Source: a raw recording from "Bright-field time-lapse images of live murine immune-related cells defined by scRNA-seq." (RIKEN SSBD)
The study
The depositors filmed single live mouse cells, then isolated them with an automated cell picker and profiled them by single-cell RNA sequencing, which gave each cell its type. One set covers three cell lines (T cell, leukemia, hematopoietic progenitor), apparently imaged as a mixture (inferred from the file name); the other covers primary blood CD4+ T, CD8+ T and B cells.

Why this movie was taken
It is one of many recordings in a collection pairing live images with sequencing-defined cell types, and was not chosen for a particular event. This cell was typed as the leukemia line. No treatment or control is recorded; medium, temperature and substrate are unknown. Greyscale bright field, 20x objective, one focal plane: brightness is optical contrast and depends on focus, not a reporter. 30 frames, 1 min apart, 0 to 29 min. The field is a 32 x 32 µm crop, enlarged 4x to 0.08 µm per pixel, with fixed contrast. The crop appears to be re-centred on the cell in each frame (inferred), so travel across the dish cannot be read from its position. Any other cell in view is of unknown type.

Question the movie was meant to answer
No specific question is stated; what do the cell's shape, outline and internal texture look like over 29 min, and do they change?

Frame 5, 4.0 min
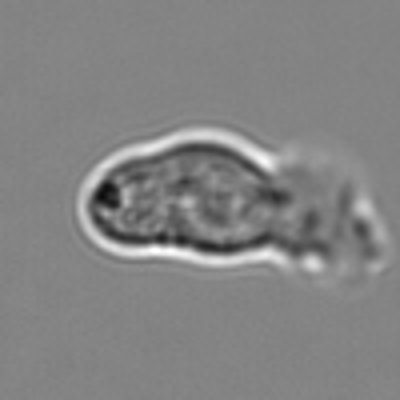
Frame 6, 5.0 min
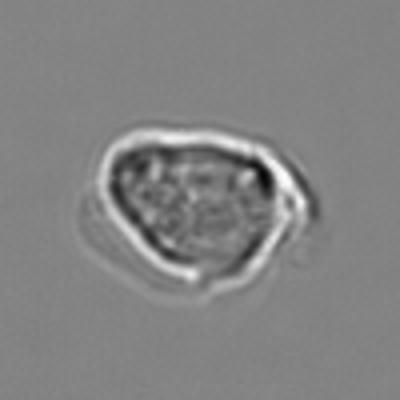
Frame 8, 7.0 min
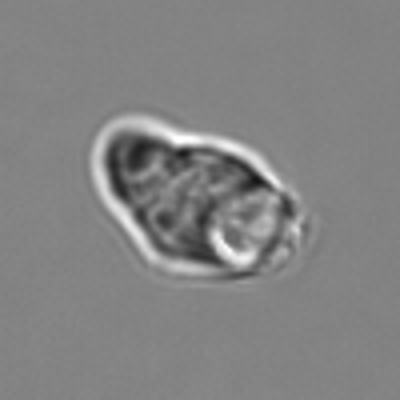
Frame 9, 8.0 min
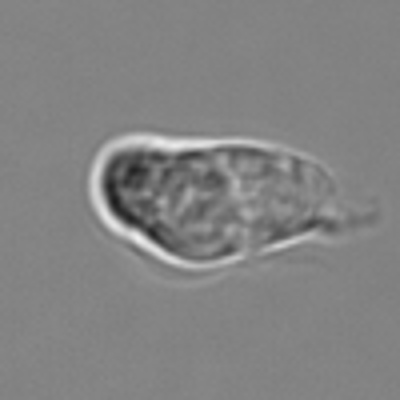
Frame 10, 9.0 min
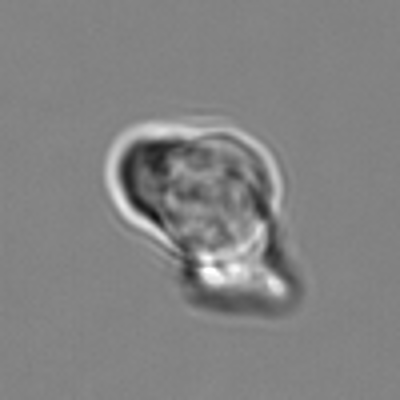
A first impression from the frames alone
Crawling stops abruptly while protrusion continues: the cell becomes anchored at its rear after one large rear-to-front surge. Seen: the cell is elongated and crawls for five minutes, spreads a broad sheet at 4 min, and has gathered its body over that sheet at 5 min. It then keeps making fronts without net travel. The notes' measurements against the background put travel at about 36 µm in 5 min, then place the rear margin within about 1 µm of one position from 8 to 28 min. Outlined area also falls by about a fifth on average after 5 min. Inference: the surge onto the sheet may have changed the cell's attachment, either by making a new rear anchor on ground the sheet had covered or by losing front traction. The largest rear step immediately precedes the stall, so a state switch looks likelier than gradual exhaustion. This is one event in one cell, and a local sticky patch is possible.

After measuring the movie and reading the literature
A crawling leukemia cell abruptly stops, rear still
One mouse leukemia cell crawled about 36 µm in five minutes, then stopped, and for at least 21 minutes its rear edge stayed within about 1.6 µm of one position while its front kept reaching out and pulling back without gaining ground.

What cannot be shown comes first. Nothing in a bright-field crop reads adhesion, so neither "anchored at its rear" nor "the front lost its grip" is tested here, and one stop in one cell cannot show what triggered it.

What is seen is solid. The crop follows the cell, but a faint background pattern lets the path be recovered: 355 frame pairs agree to a small fraction of a pixel, and a debris spot stays nearly in place as the crop slides past. The re-centred crop therefore did not produce the stop. Brightfield outlines include halo and out-of-focus fronts, so area is less certain than position; the first two minutes rest on fewer links. The cell moves 36 µm in five minutes, its rear jumps 10.2 µm between 4 and 5 min, then slows, and stays within 1.6 µm from 8 to 28 min while the front ranges over 8 µm without net gain. Area falls by about a fifth at most thresholds.

Two checks went against stronger readings. I expected the front to stall before the rear. Fits place the stops at about 5.2 and 5.8 min, a gap shorter than the interval between frames, so order cannot be claimed. And the rear is no stiller than an ordinary side of two cells that hardly travel, so its stillness alone does not show an anchor.

The cell does shorten on average, unlike neutrophils with stuck tails, which stretch. That counts against a rear anchor stopping a pulling cell, although single late frames are almost as long as during crawling, and any elongated cell that stops would shorten. It rounds up over its rear when the front collapses. Lost front grip and an ordinary stop are about equally likely. The sheet's footprint is weak as a cause: the rear settles near the body-sheet boundary.

Among other movies, one of two motile leukemia cells (plate13_15) stops once after a run, for about four minutes and without shortening. None of four trackable movies shows a run followed by so long a hold.

The record reports no motility result and no source paper was found. The nearest opened work is tail-attached Dictyostelium; T cells with front or rear attached and spontaneous pauses are also known. What remains new is one measured transition in this cell. Interference reflection imaging through many run-to-stop transitions, at several frames per minute, would show whether the front lets go or the rear takes hold.

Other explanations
1. Ordinary stop of a stop-and-go cell with no special change of attachment: about 35%, equal to the best explanation. For: a shorter run-then-stop in 1 of 2 other motile leukemia cells, spontaneous T-cell pauses, rear stillness typical of a stationary cell. Against: at least 21 min, against at most 9 frames for a held edge in the two motile comparison cells; 2 cells are too few to call this exceptional.
2. New rear anchor on the sheet's footprint caused the stop: about 12%. For: rear fixed, largest rear step just before, rear and front stop together. Against: no average stretch, no tail or fibre seen in the stall, rear not squarely on the sheet. Late single-frame lengths of 24 µm weaken the no-stretch argument.
3. Sticky or altered patch or unseen object: about 10%. No object is seen in the background mosaics, but ground under the cell is hidden.
4. Gradual exhaustion or light damage: about 5%. Rear speed does not fall before 5 min; a sudden light-induced stop is not excluded.
5. Crop, stage or registration error: under 2%. 355 consistent links; a debris spot stays within about 1.3 µm while the crop moves about 14.5 µm. Whether the pattern belongs to dish or camera is not settled.

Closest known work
Nearest: PMC3212573 (opened, passages). Dictyostelium cells occasionally attached only at the tail: the tail does not move, the rest moves. Same: fixed rear, active remainder. Different: amoeba; no crawl-to-stop transition in the passages read; attachment was judged from focus.
PMC8058417 (opened, passages): T cells with front attached and rear detached, or the reverse, citing Hornung 2020. Same: the proposed pair of states. Different: coated substrates and flow; no spontaneous switch in the passages read.
PMC5747518 (opened, passages): spontaneous T-cell pauses without cell contact. Different: confined channels and lymph node; no held rear described in the passages read.
PMC3808352, PMC9630475, PMC10431918 (opened, passages): neutrophils that cannot release the uropod. Same: fixed rear. Different: perturbed cells that elongate.
PMC7010256 (opened, passages): time-lapse of polarised chronic lymphocytic leukemia cells; no stop event in the passages read.
Left as new: only a measured run-to-stop transition with a still rear and busy front in one mouse leukemia cell.

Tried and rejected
Front stalls before rear, as evidence of lost front grip: withdrawn, the lag of about 0.6 min is under the sampling interval. Rear unusually still: not supported, ordinary sides of two stationary cells are as still. Point tether: not favoured, a whole arc is still. Interior brightness as a pause marker: fails in the other motile cells. Shortening as a general sign: absent in the one comparable stop in plate13_15. Registration or threshold artefact: rejected for the stop; the size of the area fall does depend on threshold. plate16_46: dropped, unreliable registration.

